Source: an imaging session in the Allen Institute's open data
# Fast gratings turn down four in five inhibitory neurons in the upper visual cortex

A strong visual stimulus is expected to recruit inhibition. In the primary visual cortex of this mouse, most inhibitory neurons did the opposite. High-contrast stripes drifting at 4 to 8 cycles per second suppressed 80% of 567 interneurons and excited only 5%. The suppressed majority was most active when the screen stayed blank for minutes in mid-session. Strong gratings handed activity over to a small and mostly deep minority.

The handover had an odd memory. Slow gratings suppressed the majority least, yet the cells stayed down for the second after the grating had gone. Fast gratings suppressed them more, and they began to climb back at once.

## The cells and the experiment

Cortical inhibition comes from several families of neurons. Parvalbumin (PV) cells inhibit the cell bodies of excitatory neurons. Somatostatin (SST) cells inhibit dendrites, and also inhibit other interneurons. VIP cells mainly inhibit SST cells, and so can release excitatory neurons from inhibition. Lamp5 cells, common in layer 1, and the rarer Sncg cells make up most of the rest.

In this adult male mouse, all inhibitory families were targeted with the calcium indicator jGCaMP8s. Nothing in the recording tells them apart, so every family name attached to a cell below is a guess. Eight planes, each 400 µm wide, were imaged about 9.5 times a second at depths from 33 to 364 µm, roughly layer 1 to upper layer 4.

The mouse had no task and was free to run on a disc. For an hour it saw 1,093 coarse gratings (25° per cycle) drifting in eight directions, each for 2 s with 1 s of grey between. In one kind of block, contrast varied from 5 to 80% at a drift rate of 1 Hz. In the other, drift rate varied from 1 to 15 Hz at 80% contrast. Each block ran twice, with six minutes of grey at half time. On 24 occasions the sequence skipped a beat and no grating came.

The logged stimulus times ran 20 s early and were realigned to the cells' responses. The contrast and drift rate of each trial were inferred from its condition number and checked against the responses.

Activity is given as ΔF/F, the fractional change in a cell's fluorescence, so 0.10 means 10%. A response is the change from the half second before a grating. A cell counts as excited or suppressed only if it differed significantly both from that level and from skipped trials.

## Suppression deepens and spreads as gratings speed up to 8 Hz

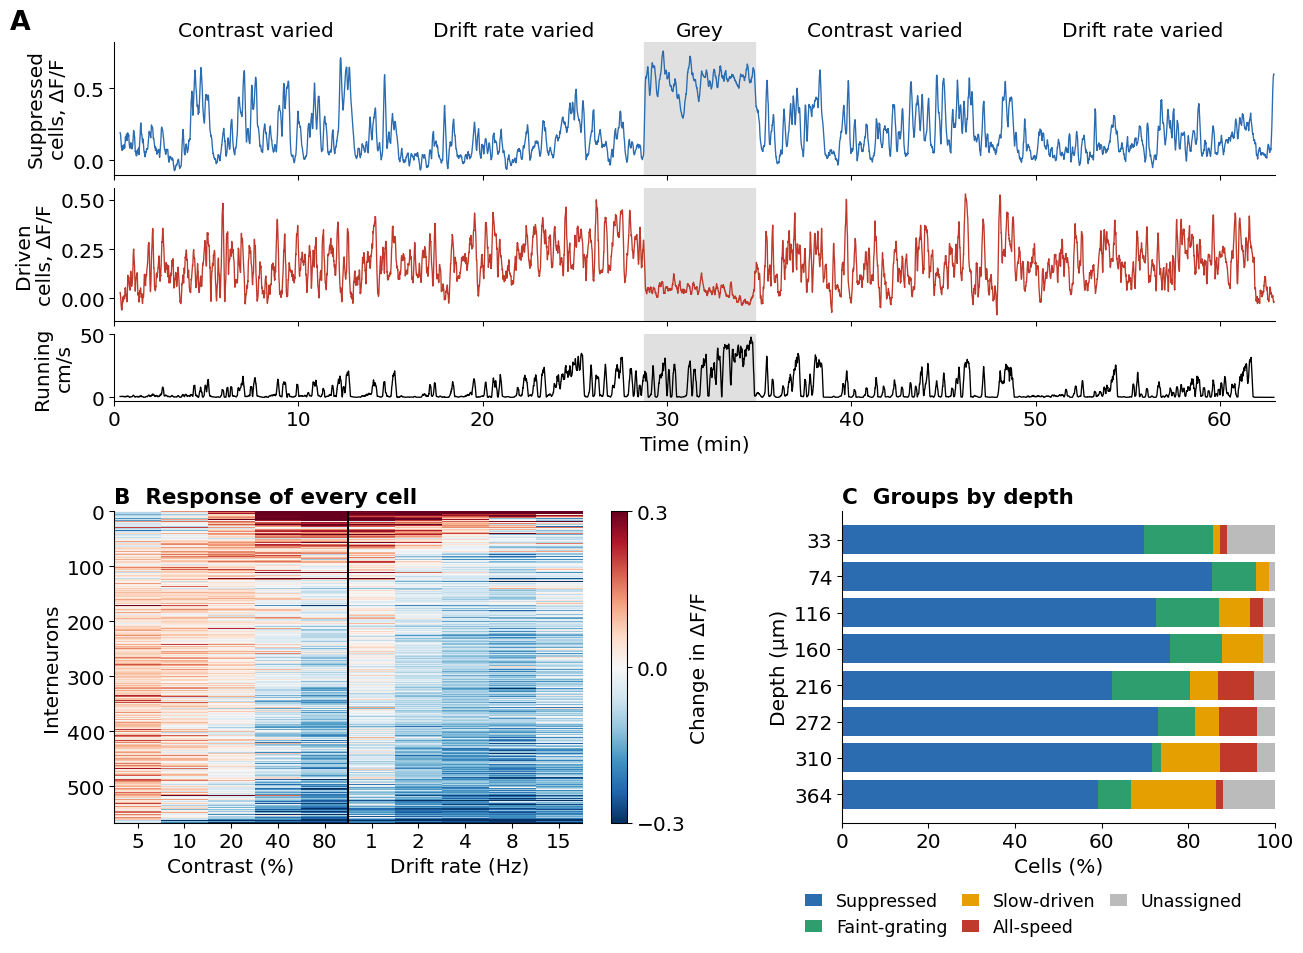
*A, activity through the session. B, responses in the second half, with cells ordered by their first-half responses. C, the groups at each depth.*

At 1 Hz and 80% contrast, 276 cells (49%) were suppressed and 83 (15%) were excited. The two effects cancelled, and the population's mean response was zero. At 4 to 8 Hz, 454 cells were suppressed and 31 excited, and the mean fell to −0.08. At 15 Hz the suppressed share eased to 67%.

Speed mattered most for deep cells. In the two shallowest planes, slow gratings already suppressed 70% of cells, and fast ones suppressed 89%. In the two deepest planes the share jumped from 28% to 71%.

The cells fell into four working groups. There were 405 plainly suppressed cells, 60 that favoured faint gratings, 49 driven by strong slow gratings, and 23 driven at both slow and fast rates. Thirty fitted none of these. The groups are convenient cuts through a graded population.

The suppression is the most secure result here. Of 402 cells classed as suppressed in the first half hour, 400 fell during fast gratings in the second. Movement does not explain it: 472 cells fell below their pre-grating level on trials when the disc barely moved. The surrounding mesh of labelled fibres, the neuropil, dimmed as well. But the fall was present in uncorrected fluorescence and survived in 445 cells when the whole neuropil signal was subtracted, with 384 also differing from skipped trials.

Other work explains part of this. VIP cells are suppressed by large, high-contrast gratings (Millman and colleagues, 2020, PMC7591255). Among molecularly identified interneurons, Sncg cells were suppressed and Lamp5 and VIP cells were mixed, while responsive PV and SST cells were almost always excited (Bugeon and colleagues, 2022, PMC9279161). That study used finer and briefer gratings, drifting at 2 Hz.

Suppression of 71% of cells below 300 µm is hard to fit into the VIP, Sncg and Lamp5 families alone. PV cells are probably among them. A plausible mechanism is that coarse, fast gratings reduce the local excitatory activity on which these cells depend. Excitatory neurons were not recorded, so this is untested.

## On a blank screen the majority climbs and stays high

When the gratings stopped at half time, the suppressed cells rose within about 3 s to a high plateau. They averaged 0.59 in the first minute of grey and 0.58 in the last. The driven cells went nearly quiet.

The mouse ran more during the grey, 60% of the time against 28% of grating trials, but this accounts for only part of the rise. With the mouse standing still, the suppressed cells averaged 0.43 on grey and 0.06 in the drift-rate blocks. With it running, the figures were 0.59 and 0.20. The climb recurred after the final grating, when the mouse had been still for a minute.

Skipped trials show the same process in miniature. The cells rose on 22 of the 24, going on average from 0.13 at the end of the previous grating to 0.47 four seconds later. One second of grey is therefore far too short for them to recover, and the level between gratings is already a suppressed level.

VIP cells are known to ramp up between familiar images and through omissions during a task (Garrett and colleagues, 2020, PMC7043888). Here a ramp appeared with no task, and in far more cells than the VIP family could supply. Release from suppression would be enough to produce it, without any signal of expectation.

One observation goes against calling the plateau a resting state. In the 20 s before the very first grating, the same cells averaged only 0.12, or 0.28 against a baseline held fixed for the whole hour. The plateau may depend on the preceding stimulation, or on a level of arousal that the mouse had not yet reached.

## At most one cell in ten is clearly excited by faint gratings

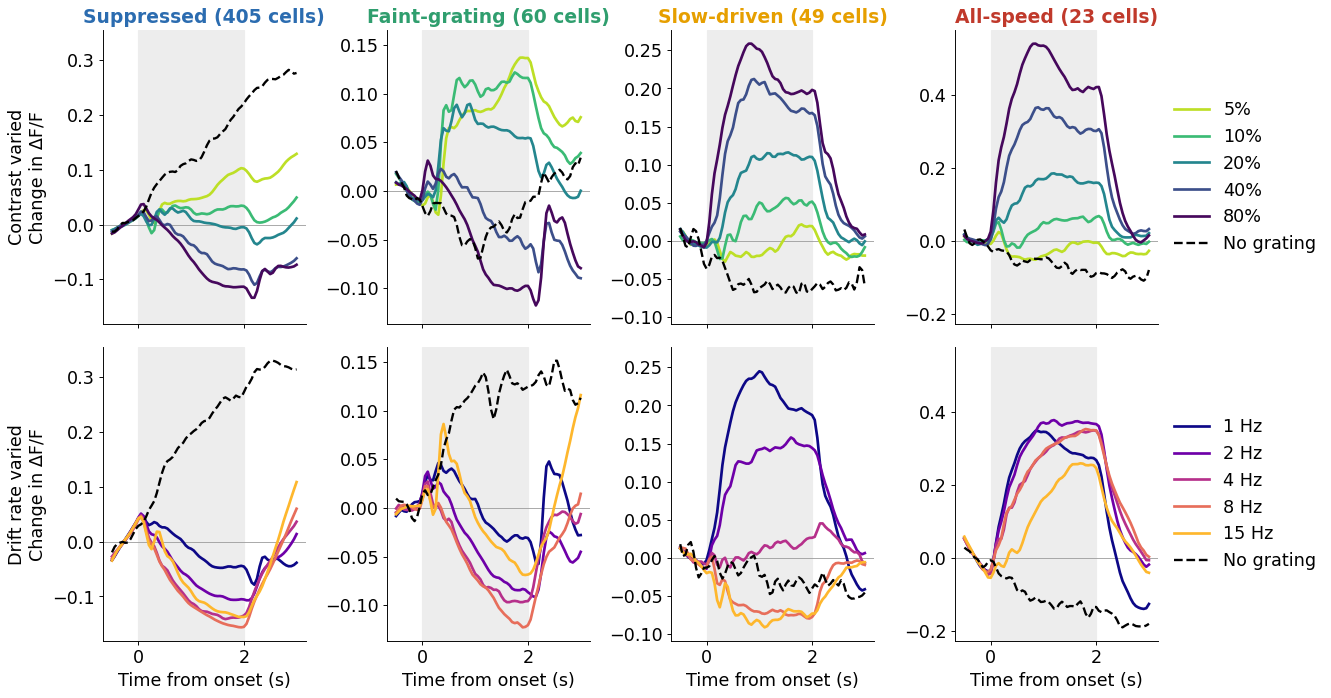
*Mean responses of the four groups. Shading marks the grating, and dashed lines show skipped trials. Vertical scales differ between groups.*

At first sight, faint gratings excited most of the population: 374 cells rose significantly during a 5% grating. Much of that rise was recovery from the previous trial. The suppressed group gained 0.06 during a 5% grating, but 0.14 on the 13 trials when nothing appeared in the same blocks. There is no sign that a grating this faint excited the group as a whole.

A minority was different, numbering from fewer than 20 to 60 cells depending on the test. The 60 faint-grating cells rose by 0.10 at 5 to 10% contrast and fell by 0.07 at 80%. They did not rise on skipped trials in the same blocks, although in the drift-rate blocks they too climbed by more than 0.1 when a grating was skipped. Their excitation began late, about 0.35 s after the grating appeared. Forty-seven of them lay at 216 µm or shallower.

This is the least sharply bounded group. The first half of the session, with few skipped trials, could not establish it alone. Still, the 60 best candidates from the first contrast block behaved as predicted in the second, rising by 0.11 for faint gratings, staying flat on skipped trials and falling by 0.09 for strong gratings. Thirty-two of them belonged to the final group.

Excitation at low contrast and suppression at high contrast is a published signature of VIP cells (Millman and colleagues). The likely mechanism is that weak input excites them before it recruits the SST cells that shut them off. The match is incomplete, however. Those VIP cells answered only motion close to front-to-back, whereas this group rose for all eight directions. The stronger bias lay in the suppressed group, which gained 0.12 for one direction of faint grating and nothing for two others, so VIP cells may be hidden there.

## A deep minority is driven, and part of it keeps up with fast gratings

The 72 driven cells responded more as contrast rose. They made up 3% of cells in the two shallowest planes and 22% in the two deepest.

The 49 slow-driven cells gave 0.21 at 1 Hz, 0.14 at 2 Hz and almost nothing at 4 Hz. At 8 and 15 Hz they fell by 0.07 to 0.08, little more than on skipped trials, so they may simply have lost their drive. The 23 all-speed cells held between 0.30 and 0.35 from 1 to 8 Hz, and still gave 0.18 at 15 Hz. Twenty of them lay at 216 µm or deeper. Eighteen brightened during fast gratings even in uncorrected fluorescence, while the tissue around them dimmed. Their flat tuning is less secure, since without neuropil subtraction the 8 Hz response was under half that at 1 Hz.

Drift rate changed the timing of the all-speed cells. At 1 Hz they reached half their peak in 0.3 s, peaked at about 0.85 s, and then adapted by a fifth. At 15 Hz they needed 0.8 s to reach half their peak and did not sag. Twenty-one of the 23 grew between the early and late parts of a 15 Hz grating.

SST cells prefer large, high-contrast gratings, and their excitatory synapses strengthen with repeated use. Both facts make them the best guess for the all-speed group, since such synapses could turn a weak, sustained input into a slow build-up.

Do these few cells suppress the rest? SST cells are known to inhibit VIP cells and, in auditory cortex, to control the responses of layer 1 interneurons (Abs and colleagues, 2018, PMC6226614). Some evidence here fits. On trials when the all-speed cells were more active than the stimulus and running predicted, suppressed cells in the upper 200 µm were less active. The correlation was −0.29, whereas mismatched trials stayed within about ±0.12. The slow-driven cells showed no such opposition (+0.07).

Other evidence does not fit. The opposition depends on removing shared neuropil light, and in uncorrected fluorescence it reverses to +0.18. Suppression also deepened from 1 to 8 Hz while the all-speed response did not grow and the slow-driven response vanished. The driven cells may contribute to suppression, but their activity cannot account for its dependence on speed.

## Slow gratings leave a hangover, fast gratings a rebound

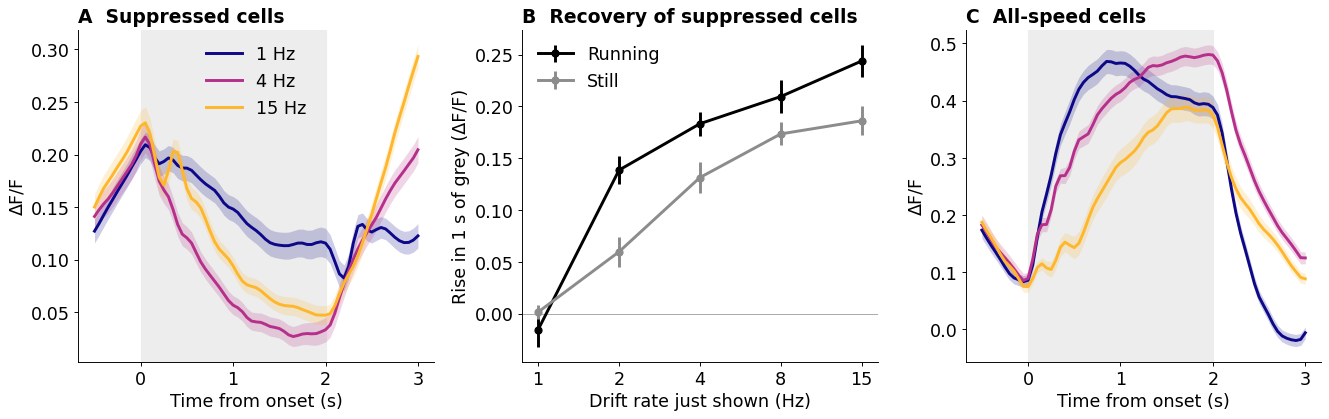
*Activity during and after 80% gratings. Grey shading marks the grating, and bands and bars are standard errors across trials.*

A 1 Hz grating left the suppressed cells at 0.12, and after a second of grey they were still at 0.12. A 15 Hz grating pushed them lower, to 0.05, yet a second later they had reached 0.26. Of the 405 cells, 321 were significantly more active a second after the fastest grating than after the slowest. Six showed the reverse.

Recovery grew with each step in drift rate: 0.00, 0.10, 0.16, 0.19 and 0.21 after 1, 2, 4, 8 and 15 Hz. The trend was the same in both halves of the session, and in both running and still trials. Deeper suppression did not simply leave more room to recover. Gratings at 2 and 15 Hz brought the cells to the same level, but they came back to 0.15 and 0.26 respectively.

The hangover reached into the next trial. With running allowed for, activity during a faint grating was 0.11 ± 0.03 lower if the previous grating had been at 80% contrast rather than 5%, and a 40% grating had at least as much effect. That is a large share of the average level of 0.27, and it was measured 2 to 3 s after the earlier grating ended.

Continued firing of the driven cells does not explain it. After a 1 Hz grating the all-speed cells dropped below their starting level, so they too were low. One guess is that slow gratings strongly adapt an excitatory input shared by both groups, while fast gratings leave that input rested. Slow GABA-B inhibition that outlasts the cells' firing is another possibility. Either way, how active these interneurons are when a stimulus arrives depends on how fast the previous one moved.

## Running lifts both sides, except the faint-grating cells

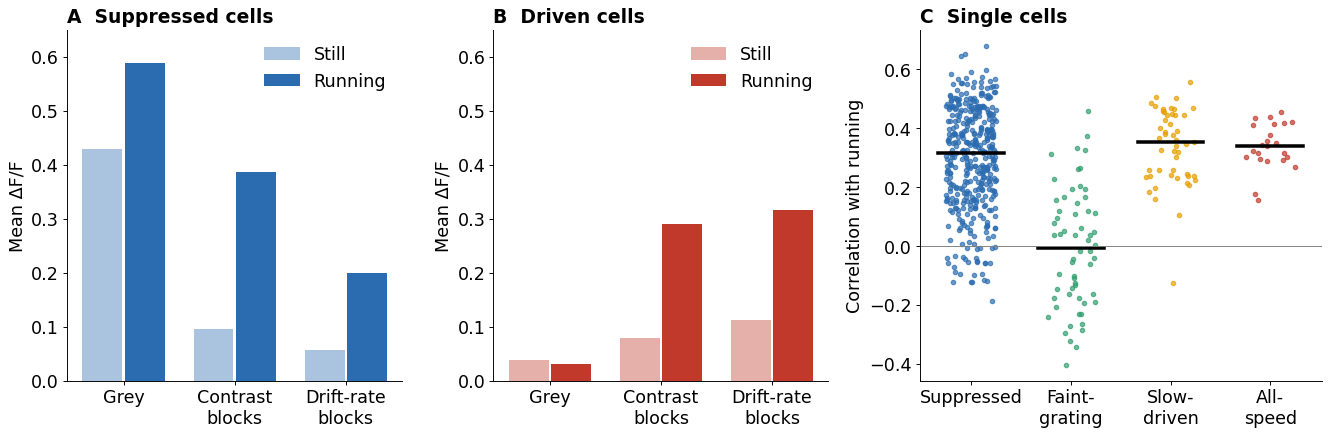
*A and B, mean activity by screen content and movement. C, each cell's correlation with running during the grating blocks, with medians in black.*

During the grating blocks, 464 cells (82%) were significantly more active with running and 35 (6%) less active. Suppressed and driven cells were similarly tied to it, with median correlations of 0.31 and 0.35. Vision pulled these groups apart, while running raised them together.

The driven cells needed a stimulus to show this. In the contrast blocks, running raised them from 0.08 to 0.29. On grey it did nothing: they averaged 0.04 when still and 0.03 when running. Running therefore seems to amplify their visual input. SST cells largely ignore running in darkness (Pakan and colleagues, 2016, PMC5030095), but in that study they followed it on a grey screen, unlike the driven cells here. The suppressed cells rose with running in every setting, as expected of cells that receive a direct arousal signal such as acetylcholine.

The faint-grating cells stood apart, with a median correlation of −0.01. They were 11% of the population but supplied 23 of the 35 cells that fell with running. Their response to faint gratings did grow with running, from 0.07 to 0.17, but their overall activity did not follow it. VIP cells typically follow running closely, so these may be an unusual VIP subtype or another family altogether.

## Tuning holds for the hour, and almost no cell is indifferent

Each cell's profile across contrasts and drift rates was similar in the two halves of the session, with a median correlation of 0.90. The slow-driven cells gave 0.20 to strong gratings in the first contrast block and 0.21 in the second.

Two groups did change. The all-speed response fell from 0.33 to 0.25 between the drift-rate blocks, declining in 19 of 23 cells. The mouse ran less in the second block, which accounts for about a third of the fall. The rest could be slow adaptation, but the deep planes also drifted in focus by 10 to 13 µm.

The faint-grating cells were more active in the second half. With the mouse still, their level rose from 0.18 to 0.35 between the contrast blocks, while the suppressed cells stayed at 0.12 to 0.13. Candidates chosen from the first block alone also rose. The size is uncertain, because these cells started the session bright, and against a fixed baseline the rise is only about half as large. A lasting change of internal state after the long run at half time is one guess, but no pupil measurement was available to test it.

Only 3 of the 567 cells showed neither a response to any single contrast or drift rate nor a preference among the gratings. They were noisy and barely brighter than their surroundings, and even they were slightly suppressed once trials were pooled. Completely silent cells may have escaped detection, and stray neuropil light could lend a dim cell a weak response. Among the visible interneurons, those that gratings failed to excite were nearly all being turned down by them.

## What this session can and cannot say

In one patch of cortex in one mouse, strong gratings shifted activity from a broad population of interneurons to about one cell in eight when they were slow, and one in twenty when they were fast. Drift rate set both how far the majority fell and how quickly it returned.

Whether excitatory neurons received less inhibition overall is unknown. Calcium does not measure transmitter release, it reports fast-firing cells poorly, and a few driven cells with wide axons could outweigh many quiet ones. The firm result concerns which interneurons were active and when. Their molecular identities would show whether the all-speed cells are SST cells, and whether PV cells really belong to the suppressed majority.

